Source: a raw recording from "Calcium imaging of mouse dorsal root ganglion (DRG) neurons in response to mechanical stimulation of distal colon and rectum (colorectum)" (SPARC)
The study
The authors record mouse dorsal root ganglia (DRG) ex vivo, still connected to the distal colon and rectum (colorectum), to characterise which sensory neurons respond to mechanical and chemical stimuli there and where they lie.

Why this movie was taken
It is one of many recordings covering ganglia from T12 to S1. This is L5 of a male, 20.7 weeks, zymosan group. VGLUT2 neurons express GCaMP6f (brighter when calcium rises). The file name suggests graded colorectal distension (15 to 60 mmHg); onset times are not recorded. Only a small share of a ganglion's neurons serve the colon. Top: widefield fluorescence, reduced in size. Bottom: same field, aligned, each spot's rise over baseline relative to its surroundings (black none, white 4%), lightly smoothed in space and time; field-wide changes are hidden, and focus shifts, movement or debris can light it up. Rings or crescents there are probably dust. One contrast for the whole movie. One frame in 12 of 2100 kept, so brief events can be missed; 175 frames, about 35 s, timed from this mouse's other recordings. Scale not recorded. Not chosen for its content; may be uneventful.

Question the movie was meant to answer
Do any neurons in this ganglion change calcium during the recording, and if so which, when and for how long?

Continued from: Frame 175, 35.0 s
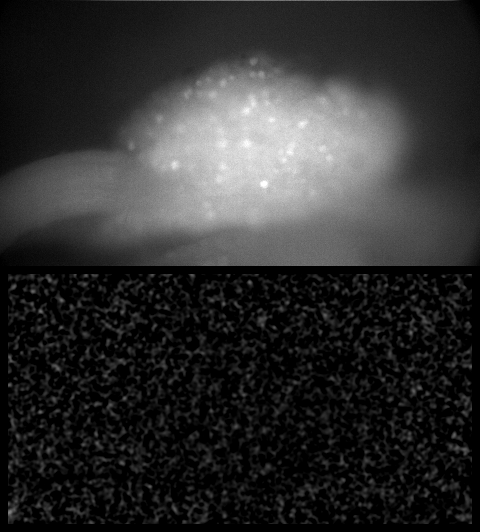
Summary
L5 sensory neurons carry signals from peripheral tissue to the spinal cord. When spikes reach a cell body, calcium enters through voltage-gated channels and GCaMP6f brightens within a fraction of a second, then fades over one to two seconds [PMC6513768]. No clearly visible soma did this in the 35 s: the bright somata kept their relative brightness.

The ganglion itself slid and returned four times, at about 5.4–10.3, 12.3–16.8, 18.5–23.2 and 24.9–30.0 s, each time further (about 8%, 25%, 35% and 50% of a soma diameter). A second distension recording of this ganglion has the same timing, and published work with this preparation used 5 s steps of 15, 30, 45 and 60 mmHg [PMC6513768], so these are probably the four pressure steps. The trunk junction was disturbed at most of these transitions, with gain on the ganglion side at each pull and, more clearly at the first three releases, on the trunk side.

Three small sources without a distinct cell body came and went. One beside two pale somata rose at about 10.7–17, 17–22 and 30–34.8 s. A rounder one higher up brightened in brief bouts near 9, 11.5, 13.2, 15.1, 16.2, 18.9 and 22.3 s. A third, soma-sized and toward the end away from the trunk, rose from about 25.7 s, peaked near 28.5 s and was gone by about 31.8 s.

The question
The movie answers this partly. No in-focus soma shows a convincing change. The third source is the best candidate for a distension response: it was flat during the first three steps, built up over about two seconds in the fourth, and faded over one to two seconds after release, while optical artefacts jumped with the movement and vanished with it. It did not appear in the second distension recording despite an equal displacement, so it is not a simple movement effect, but neither was it repeated there; the focal plane may differ. The other two sources rose and fell without regard to the steps, so they are more likely ongoing activity, or in the case of the narrow one a particle, than colonic responses. Deep cells may be missed. Skipped frames matter less, since the kept frames are 0.2 s apart and GCaMP6f fades more slowly than that. The step times are inferred from movement, not recorded.

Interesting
1. The third source behaves like a high-threshold afferent that fires only at the highest pressure. In published recordings only 7 of 791 colorectal afferents lay in L5, and all seven were high-threshold muscular afferents [PMC6513768]. Confidence is low to moderate: one event, coinciding with the largest movement. Repeated 60 mmHg steps at the same focal plane, a colonic tracer, and pulling the nerve without distending the colon would test it.

2. The upper source fired, if it is a neuron, in at least six bouts, both during and between steps, and was silent in the strongest one. Ongoing activity after zymosan inflammation is a guess. In the shear recording its site brightened along with a large displacement, so movement can mimic it. Full-rate confocal imaging, with a spike blocker such as tetrodotoxin (some nociceptor spikes resist it), would help.

3. Ganglion movement can serve as a stimulus clock when no onset times are saved. Colonic contractions are a poor explanation: the timing repeats between recordings, and the published bath contains nifedipine and indomethacin [PMC6513768], which should suppress them. Recording pressure together with the images would confirm it.

